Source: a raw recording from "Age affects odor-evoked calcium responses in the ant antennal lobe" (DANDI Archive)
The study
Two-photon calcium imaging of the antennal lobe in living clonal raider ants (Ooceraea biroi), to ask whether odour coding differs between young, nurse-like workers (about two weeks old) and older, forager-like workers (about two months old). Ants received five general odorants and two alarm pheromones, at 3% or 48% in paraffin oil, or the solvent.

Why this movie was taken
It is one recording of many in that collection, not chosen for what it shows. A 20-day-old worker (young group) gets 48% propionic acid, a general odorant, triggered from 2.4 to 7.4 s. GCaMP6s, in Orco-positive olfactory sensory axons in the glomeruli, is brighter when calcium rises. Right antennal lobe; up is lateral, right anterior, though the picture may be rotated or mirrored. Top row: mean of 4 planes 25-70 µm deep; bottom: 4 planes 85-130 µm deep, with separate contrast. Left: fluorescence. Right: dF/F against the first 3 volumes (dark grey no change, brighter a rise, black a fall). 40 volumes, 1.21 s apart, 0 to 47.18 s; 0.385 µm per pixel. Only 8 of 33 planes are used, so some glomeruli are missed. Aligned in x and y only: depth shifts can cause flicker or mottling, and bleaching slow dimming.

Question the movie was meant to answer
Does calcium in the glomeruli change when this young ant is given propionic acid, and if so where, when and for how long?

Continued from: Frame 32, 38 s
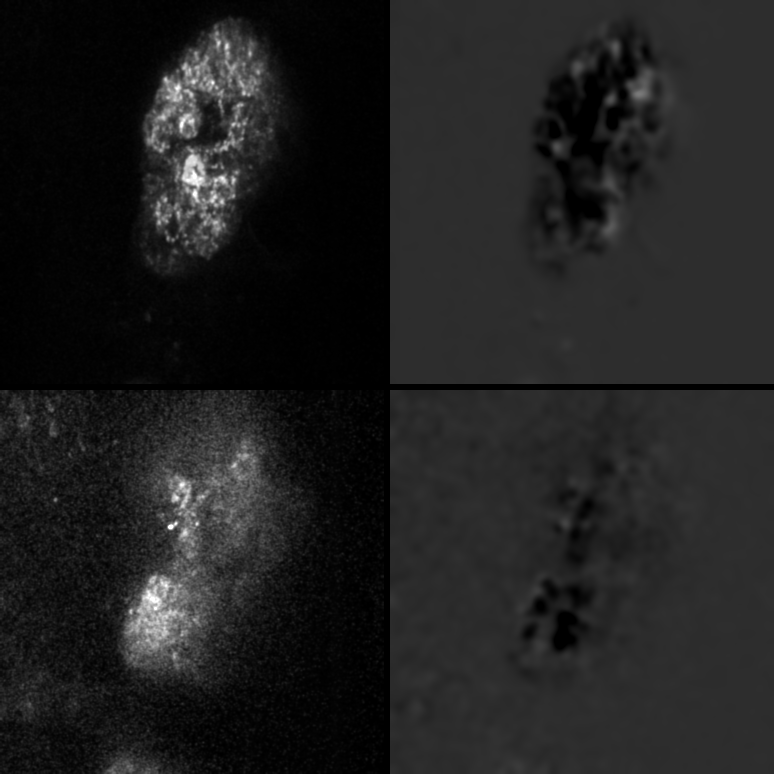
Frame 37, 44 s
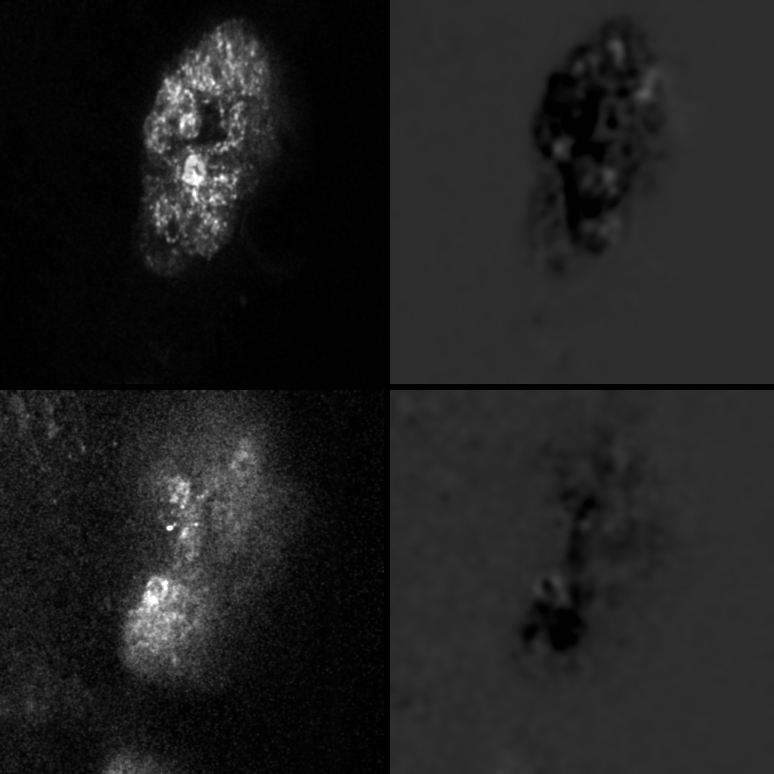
The lobe has returned to slow drift about 36 s after the odour trigger ended, and no glomerulus gives a fresh propionic acid signal. Its outline and both bright superficial glomeruli hold their places, so the large movement is over. In the deep planes, the lateral edge of the medial cluster gradually resolves into a ring around a dark core, probably the ring that broke up at 33 s. In honeybees, most sensory axons end in a glomerulus's outer rim, so this could be one glomerulus cut through its middle. Its dF/F rise is also ring-shaped, with loss in the core, which fits a change of section better than late excitation, though a weak calcium rise cannot be excluded.

Superficial signal has levelled off, with the whole lobe at about 82-85% of its first volumes and the posterolateral and medial terminals only slightly lower. The remaining loss is finer-grained and arranged differently from the compact patches seen before the jump, so it more likely reflects bleaching and a residual mismatch of planes than continuing inhibition. The deep medial loss becomes more compact.

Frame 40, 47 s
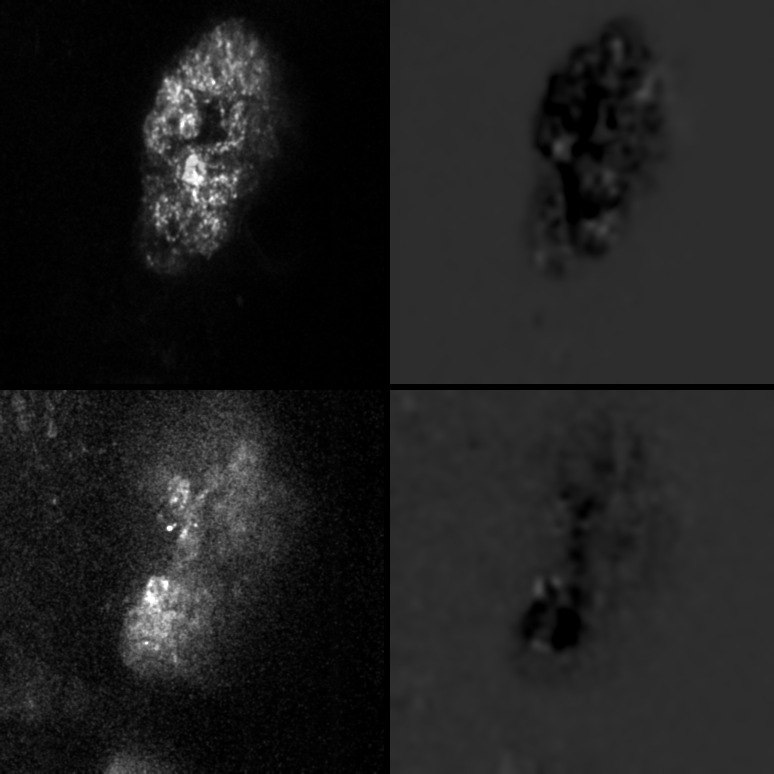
The recording ends with the sensory terminals in slow, low-level drift, about 40 s after the odour trigger ended, and no further glomerulus switches on. In the deep planes, the ring at the lateral edge of the medial cluster becomes less clear and its ring-shaped dF/F rise shrinks to fragments. The axon-like process sharpens at 45-46 s, then fades again. Such brief redrawing supports reading the ring as a changing section rather than late excitation. The superficial lobe stays at about 82% of its starting signal, with its former compact losses now close to that level.

For the movie's question, the best candidate for excitation is the posterior-edge input, which rose by about 85% after odour onset and was back at baseline by 19 s. The lateral end rose more weakly and for longer. Compact superficial losses grew from 8 s, bottomed near 20-25 s and then eased, consistent with slow suppression. A second acid trial in this ant repeats the lateral rise and the losses, with only a weak edge rise; another ant gives a strong edge rise to the acid. Reproducible movement is not excluded, unsampled glomeruli may differ, and acid-sensing neurons lacking Orco would be invisible here.

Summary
Olfactory sensory axons carry odour signals from the antenna to the antennal lobe's glomeruli. Spikes let calcium into their terminals, which GCaMP6s reports in Orco-positive axons. At 0 s the lobe was at rest, with two bright superficial glomeruli beside an unlabelled gap. A lobe-wide fade, probably bleaching, had already begun before the odour. Late in the odour trigger (2.4-7.4 s), a glomerulus-sized patch at the posterior superficial edge began to brighten; it peaked about 85% above baseline at 11-13 s and was back at baseline by 19 s. Terminals at the lateral end rose by about 15% from 13 s and stayed up until about 30 s. From 8 s, compact losses formed in the posterolateral and medial superficial lobe and the deep medial cluster. The superficial ones reached about 60-65% of baseline near 20-25 s, with the terminals' arrangement largely kept, and then began to recover. The deep planes drifted somewhat more. The brain jumped at 33 s, moved farthest at 34 s, and largely returned by 38 s, probably through a muscle or gut contraction. Slow drift continued to 47 s, with the lobe at about 82% of its starting signal.

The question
Probably yes. The clearest candidate rise is at the posterior edge, from about 6-7 s to 17-18 s; the lateral end rises more weakly from 13 to about 30 s, and terminals beside the medial patch rise late, from 17 to about 28 s. Falls in the posterolateral and medial superficial lobe last from 8 s until after 30 s. A second propionic acid trial in the same ant gives a similar superficial map at 13 s (correlation 0.73), while its alarm pheromone trial does not, and excites the deep medial cluster strongly instead. The posterior-edge rise is weak in the second trial but strong in another ant given the acid. The medial fall is not specific, because it also develops with the alarm pheromone. Reproducible movement and bleaching may contribute, most of all in the deep planes. Frames from 33 to 36 s show movement, not response. Unsampled glomeruli and Orco-negative acid-sensing neurons remain possible.

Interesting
1. One posterior-edge input is excited briefly, peaking after the odour trigger ends. Odour delay, lingering acid and GCaMP6s decay could explain the timing. Confidence is moderate, because the second trial shows it only weakly. Repeated acid and solvent trials, with odour arrival measured at the antenna, would test it.

2. Compact losses neighbour the rises and outlast the odour by more than 20 s. They could mean suppressed spontaneous firing or GABAergic presynaptic inhibition; in flies, propionic acid also gives negative responses in some glomeruli [PMC5960692]. Confidence is low to moderate. Depth registration and a calcium-insensitive reference label would test for a real fall; GABA-receptor blockers and antennal recordings would separate the two sites.

3. Some glomeruli have a dim core: the brightest superficial one is a clear ring at 36 s, and a deep one near 44 s. Orco-positive axons may end mainly in the rim, leaving the core to other neurons. The ring is clear, but its meaning is moderately uncertain. High-resolution stacks with projection-neuron and synapse labels would test it.

